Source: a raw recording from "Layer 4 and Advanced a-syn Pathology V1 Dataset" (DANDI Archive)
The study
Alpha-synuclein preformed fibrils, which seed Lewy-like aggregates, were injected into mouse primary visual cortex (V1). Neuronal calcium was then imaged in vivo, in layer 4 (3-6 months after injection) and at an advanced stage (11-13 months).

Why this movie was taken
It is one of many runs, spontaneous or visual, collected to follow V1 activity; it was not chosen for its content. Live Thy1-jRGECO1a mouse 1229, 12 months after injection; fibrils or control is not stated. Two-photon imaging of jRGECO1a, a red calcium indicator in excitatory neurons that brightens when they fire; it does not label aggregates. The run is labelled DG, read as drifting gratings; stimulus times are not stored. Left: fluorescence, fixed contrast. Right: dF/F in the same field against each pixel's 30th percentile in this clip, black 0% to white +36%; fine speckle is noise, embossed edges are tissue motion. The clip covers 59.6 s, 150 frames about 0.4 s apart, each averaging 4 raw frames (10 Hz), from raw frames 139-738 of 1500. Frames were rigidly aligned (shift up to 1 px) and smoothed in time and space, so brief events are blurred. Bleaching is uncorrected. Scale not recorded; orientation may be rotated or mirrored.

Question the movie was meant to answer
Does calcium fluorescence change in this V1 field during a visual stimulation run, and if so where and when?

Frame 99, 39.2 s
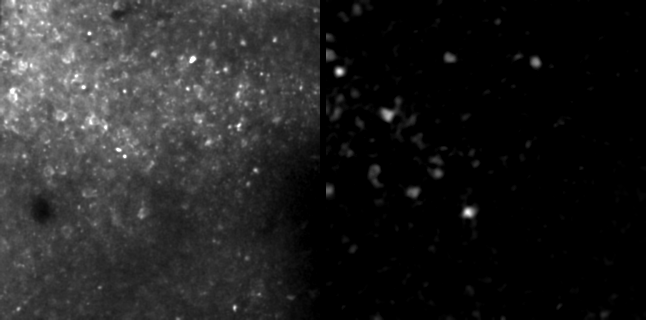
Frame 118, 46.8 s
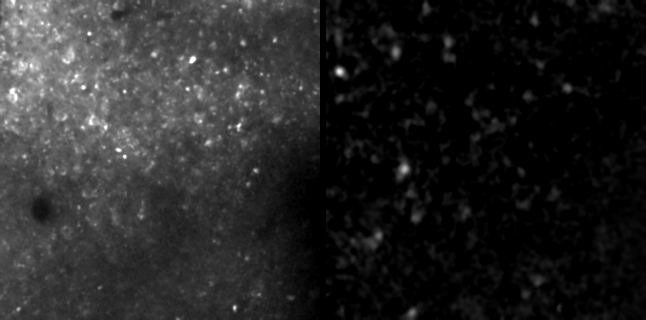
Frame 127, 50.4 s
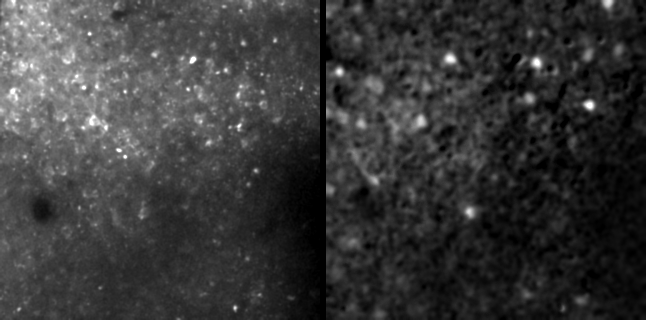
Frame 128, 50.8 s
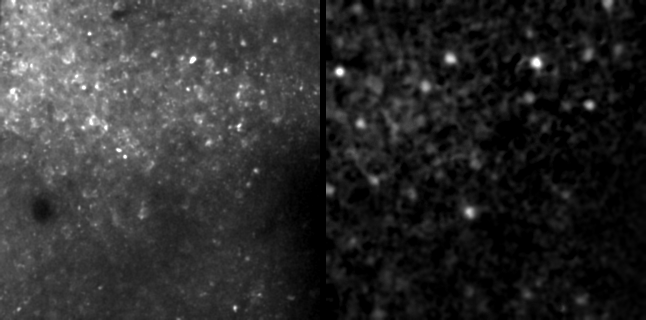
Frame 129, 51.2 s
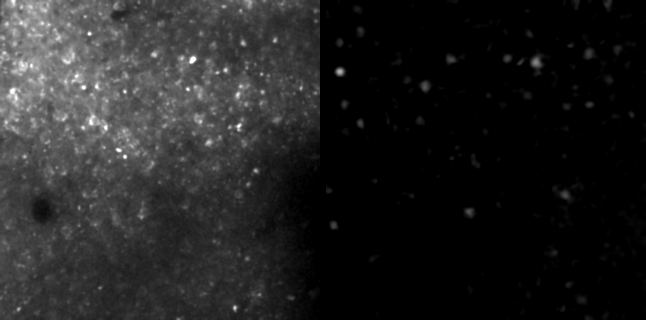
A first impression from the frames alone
The same sparse ensemble lights up twice, at 38.8 s and 50.4-50.8 s, with a partly different membership the second time. At least four separated somata at matching positions are bright together in both episodes, and several outlast the abrupt neuropil drop that follows each (39.2 and 51.2 s). The second episode lacks the strong inverted-triangle neuron of the first. It adds the pyramidal-shaped neuron and a cell toward the dim side, which also appear together with the rounded cell at 30.4 s. Co-tuned V1 cells answering the same grating would recur as a set. The changed membership may mean response variability, a nearby direction, or mixing of two ensembles. The notes describe the cells separately and do not identify the ensemble repeat.

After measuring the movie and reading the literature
Four cells flash together twice, on a beat
Four nerve cells in a mouse's visual cortex brightened together twice, 12 seconds apart, and three of them follow a 4-second beat that is probably the visual stimulus, but whether the four form a fixed team is not shown.

What cannot be tested comes first. The stimulus order is not stored, so nobody can tell from this clip whether the two episodes followed the same grating; treatment is also unstated.

What is seen is real. All four named cells brighten at about 38.8 s and again at 50.4-50.8 s, peaking at 39-63% and then 38-52% above baseline, while the surrounding tissue rises 10% or less. Positions agree within 1.4 pixels, and bright puncta stay quiet (1 of 39, then 0 of 39 above 0.15). All four stay above baseline one frame after the neuropil has fallen, although time smoothing may contribute. Membership changes: the inverted-triangle cell is nearly absent the second time and a dim-side cell joins, as at 30.4 s. The pyramidal cell's return is weak.

The reader could not see the beat beneath this. Three of the four cells fluctuate most strongly about every 4.0 s, and still do when the two episodes are masked out; the below-centre cell does not. On an identical grid, 140 of 784 patches follow the beat here and 104 in the mouse's second grating run, against 3 and 8 in two spontaneous runs. It is weaker in a second mouse (39) and near background in a third (12), whose raw neuropil nevertheless carries it. Event times and global brightness in this movie do not establish it on their own. I infer that the beat is the grating cycle. The episodes lie three cycles apart.

Is it one ensemble? The evidence is mostly against a firm claim. Over 15 cycles the four cells correlate at 0.42, but at 0.02 once the two cycles that picked them are removed. Shuffles preserving each cell's response count and each cycle's size make the overlap unlikely at one of four thresholds only. Freely shifted traces give as large an overlap somewhere in 54% of shuffles. Across all regions, 30.4 s resembles 50.4 s more than 38.8 s does. Neither of two other grating movies tested shows a significant repeat, and these cells appear in no other clip.

So the co-brightening is confirmed for four cells, twice; stimulus timing is likely for three of them; a co-tuned team remains possible. Even that would be familiar: V1 ensembles recur with partly changing members (PMC8376248), and this mouse line responds to drifting gratings. Nothing here bears on fibrils. The full run with its stimulus order would settle it.

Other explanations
Within or beside stimulus timing, why these four on these two cycles (about 100% in total):

1. Coincidence of separately variable, mostly stimulus-timed cells (about 50%). For: circular shifts give an equal or larger overlap somewhere in 54% of shuffles, 40% when the 4 s phase is kept; correlation 0.02 elsewhere. Against: 1 of 4 thresholds significant; the shared cells are among the strongest.

2. Same or neighbouring grating recruiting a co-tuned set (about 38%). For: compact and below-centre cells each have their two largest cycle responses here. Against: whole-population similarity 98-128 is -0.015, and 77-128 is the most similar pair at 0.25; the inverted-triangle cell is missing. Direct test impossible here.

3. Ensemble reactivated independently of the stimulus (about 7%). For: below-centre cell has no beat. Against: one repeat, timed on the beat.

4. Focus or motion (about 3%). For: image match dips at 97, 98 and 127 (0.968, 0.967, 0.961; median 0.973), and sharpness has 10% of variance at 10 frames. Against: shifts have 2-4%; puncta do not rise (1 and 0 of 39); signals are soma-shaped.

5. Pathology or hypersynchrony (about 2%): only 9 and 13 of 141 regions exceed 0.15 at the two frames. Treatment unknown, so untested.

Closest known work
Nearest: PMC8376248 (opened, passages read). V1 layer 2/3 ensembles recur at rest and under a single-orientation drifting grating, with stable and transient ensembles, tested against shuffles. Same: recurring groups with partly changing members. Differs: many repeats, GCaMP6, tracked over weeks, no fibrils. What is left as new here: only the preparation (12 months into a fibril study, treatment unknown); the ensemble claim itself is not established.
PMC6181368 (opened, passages): Thy1-jRGECO1a V1 cells respond to drifting gratings in 8 directions. Same line and area; no fibrils or ensembles.
PMC4534383 (opened, passages): shared gain and offset explain V1 trial variability; passages read concern cat electrode arrays.
PMC5519560 (opened, passages): grating-evoked V1 neuropil is more reliable than somata.
PMC8643497 (opened, passages): fibril-seeded mice show raised activity and synchrony in somatosensory cortex; different area and injection site.
PMC11015011 (not opened, abstract): V1 ensembles during visual stimulation.

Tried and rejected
Frame-pair pattern correlation: 98-128 is 0.55 (top 0.1% of pairs), but shuffle maxima have median 0.77. Hypergeometric p=0.0007 ignores unequal cell rates and choice of pair. Random-four-cell p=0.002 is circular, since the four were chosen from these cycles. Lag analysis for a fixed stimulus order: no clear repeat lag. Population spectrum and event phases missed the beat here; continuous traces found it. In-phase and anti-phase mean amplitudes did not differ (0.059 and 0.061; regions above 0.2: 82 and 88). About 18 of 41 beat-following regions are anti-phase and may reflect the local-neuropil denominator; 29 of 41 hold in raw fluorescence. Cell-level controls were weak (6 regions in 1229 spontaneous, 12 in 1167 grating with 0 at 10 frames, 1140 mostly noise in 1167 spontaneous), so a matched grid was used.

Could processing have made it? Four-frame averaging and 1-2-1 smoothing widen transients and may exaggerate simultaneity within about 1 s, and can lengthen apparent persistence past the neuropil drop by a frame. They do not make the 4 s beat: two spontaneous movies with the same processing lack it. The dF/F display baseline plus fading exaggerates the black frames; fluorescence was used instead. The 60 s excerpt leaves only 15 cycles, and a longer view might strengthen or dissolve the ensemble.

